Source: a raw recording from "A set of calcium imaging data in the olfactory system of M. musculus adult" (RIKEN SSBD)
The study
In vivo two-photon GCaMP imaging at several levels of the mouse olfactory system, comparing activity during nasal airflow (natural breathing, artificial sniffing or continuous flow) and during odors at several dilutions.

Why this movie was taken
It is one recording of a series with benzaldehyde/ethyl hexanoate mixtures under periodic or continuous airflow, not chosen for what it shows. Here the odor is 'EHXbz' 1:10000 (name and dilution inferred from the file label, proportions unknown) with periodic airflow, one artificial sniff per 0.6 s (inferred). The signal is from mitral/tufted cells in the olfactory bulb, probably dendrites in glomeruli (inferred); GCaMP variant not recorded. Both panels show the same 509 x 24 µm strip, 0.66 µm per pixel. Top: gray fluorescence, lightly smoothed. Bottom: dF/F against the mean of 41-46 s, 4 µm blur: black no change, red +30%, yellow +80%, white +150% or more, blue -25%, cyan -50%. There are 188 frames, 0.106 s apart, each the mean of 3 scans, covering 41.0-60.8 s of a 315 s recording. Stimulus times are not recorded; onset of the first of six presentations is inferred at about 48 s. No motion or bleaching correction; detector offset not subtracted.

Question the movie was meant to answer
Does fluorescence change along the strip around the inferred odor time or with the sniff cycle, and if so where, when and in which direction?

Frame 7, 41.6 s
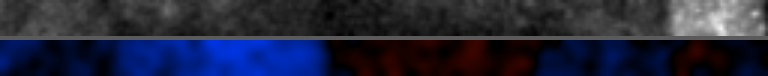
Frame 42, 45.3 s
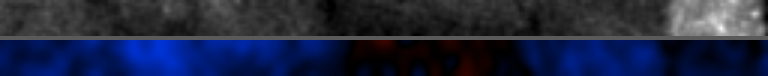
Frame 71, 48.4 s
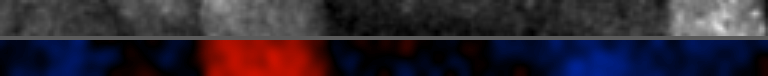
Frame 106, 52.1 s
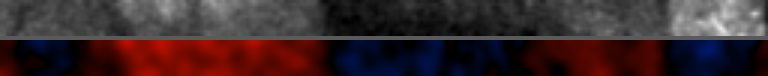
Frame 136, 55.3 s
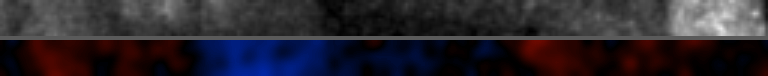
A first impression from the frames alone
Odor silences one airflow-paced glomerulus while the one touching it keeps cycling. The earlier notes record that the neighbour misses two airflow peaks and stays about 12-26% below its mean from 48.8 to 50.1 s, then returns to its usual peak near 50.3 s without an obvious rebound. The sheets show it deeply low at 49.5 and 50.0 s, and the kymograph shows the leader's cycle unbroken over the same time. Airflow drive and odor-evoked suppression are therefore separable between glomeruli that share a border. Glomerulus-specific inhibition by periglomerular or short-axon cells is a reasonable inference. Loss of sensory drive, for example by odor antagonism at the receptor, is an alternative that a mixture makes plausible. A uniform depth shift would not spare the leader.

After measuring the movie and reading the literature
Odor quiets one airflow-paced glomerulus; neighbor keeps cycling
During one odor presentation, one patch of a mouse's olfactory bulb that normally brightens with every puff of air went dim for two puffs, while the patch touching it kept its rhythm almost unchanged.

The cause could not be tested here: no single odorants, no input recording, no GABA block, no valve trace, and only the first of six presentations. What can be tested is the event itself.

Several patches of this olfactory bulb strip brighten once per artificial sniff (period 0.601 s). Two of them touch and behave as separate blocks; that they are glomeruli is inferred. The narrower patch has a peak in 31 of 33 airflow cycles. The two it misses are consecutive, 48.8-50.0 s, where it stays 30-66% below its mean in the linearised gray panel (12-26% in the colour panel). None of 150 other windows comes close in mean or amplitude. The loss begins at frames 76-77, one or two frames after the quoted start. The touching leader peaks in 33 of 33 cycles. Failed airflow and global dimming are excluded; in-plane movement is below half a display pixel, and clipping is absent. Averaging three scans per frame varies peak height but cannot make two peaks negative.

Suppression of the same patch recurs in both continuous-flow movies, so 3 of 3, all in one field. There it has no detectable airflow cycle, dips twice in mirror image to the excited patch on its other side, and overshoots afterward. Odor therefore reduces it without a pulsed airflow cycle too.

Several measurements narrow the claim. The leader is not indifferent: during the odor its phase advances by about 10-15 ms, outside its whole range elsewhere, its amplitude is at the bottom of that range, and it responds to odor in both continuous movies. Its unbroken rhythm may combine airflow and odor drive. The suppressed patch was already drifting down before the odor, its next two peaks were the movie's highest, so a weak rebound is possible, and it shows slower dips half as deep in one continuous movie without inferred odor. A third paced patch is too irregular to classify. The statement therefore covers one pair in one presentation.

On mechanism, the first reader favoured local inhibitory interneurons. Dual-colour imaging found suppressed mitral/tufted calcium nearly always accompanied by suppressed glutamate (PMC8059884), which favours lost excitatory drive; yet suppression was commoner in calcium than glutamate under anesthesia there, and sparse strong lateral inhibition is documented (PMC6367436). Dip and neighbouring excitation coincide within a 0.106 s frame. I hold the two about equal. Receptor antagonism needs the single odors.

Odor suppression of ongoing mitral/tufted activity is well known (PMC6597857; PMC8059884). The source paper, probably Iwata et al. 2017, could not be opened and may plot these traces. What remains is a clean side-by-side example.

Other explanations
1. Lateral or intraglomerular inhibition, about 0.45, indistinguishable from the leading idea here. For: N abuts strongly excited A and dips with it; sparse strong lateral inhibition exists (PMC6367436). Against: PMC8059884 reports little evidence for it. No causal order is visible at 0.106 s. 
2. Mixture antagonism in the strict sense, about 0.03 (within the sensory idea). Widespread in sensory neurons (PMC7335155), but it means one odorant reducing the response to another; untestable without components. 
3. Movement or focus, under 0.03: in-plane shift ≤0.4 display px, L spared, border sharp. No structural channel, so a local depth change is not formally excluded. 
4. Loss of airflow, under 0.02: L cycles in 33 of 33. 
5. Slow spontaneous fluctuation of N, under 0.02 in the periodic movie (0 of 150 windows), though slower dips half as deep occur in movie 7. 
6. L's cycle is maintained or reshaped by added odor drive: not excluded, given its phase advance and its odor responses in 2 of 2 continuous movies. This limits the claim that airflow drive was spared.

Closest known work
Nearest opened: PMC8059884 (passages): suppressed mitral/tufted glomerular calcium with matching glutamate suppression. Same: odor-suppressed output glomeruli. 
PMC6597857 (passages): artificial inhalation; odor suppression of ongoing mitral/tufted activity, citing about a third of cells in earlier work and more at 2 Hz artificial inhalation. Same: inhalation-linked suppression; differs: single cells, 0.25 Hz. 
PMC7378796 (passages): sniff-locking without odor, plus inhibitory odor responses. 
PMC6367436 (passages): sparse lateral inhibition; no odor imaging. 
PMC7335155 (passages): antagonism in sensory axons; inhibitory responses in glomeruli mentioned. 
PMC13116878 (passages): cites Iwata 2017 for airflow responses in about half of glomeruli. 
PMC11908152: not opened, search listing only. 
Not openable: Iwata 2017; Inagaki 2020 (title cited). 
Left as new against the papers opened: only the side-by-side example, in which an odor cancels the airflow peaks of one domain while the touching domain keeps them.

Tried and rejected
Motion, saturation, clipping: do not explain it. 
Display and averaging: dF/F scaling is not the cause, as the gray panel alone shows the dip and the colour panel agrees per cycle; percentages do depend on the unknown offset. Each frame averages 3 scans and a sniff spans 5.66 frames, so peak heights beat by sampling, but 31 of 33 cycles set that range (0.29-0.52) and the two missing peaks are negative. Excerpting: only 20 s of 315 s is shown, so repetition over presentations cannot be judged. 
Bleed-through from A: wrong sign, no gradient across N. 
Onset order: F leads slightly (9.5 SD at frame 76, N -2.4), N and A at frame 77; depends on signal size. 
Generalising to airflow-paced domains: rejected. Of three strongly paced (N, L, E), one is suppressed, one keeps cycling, and E is too irregular to classify (cycle maxima 0.04-0.77; 0.64 then 0.07 during odor).

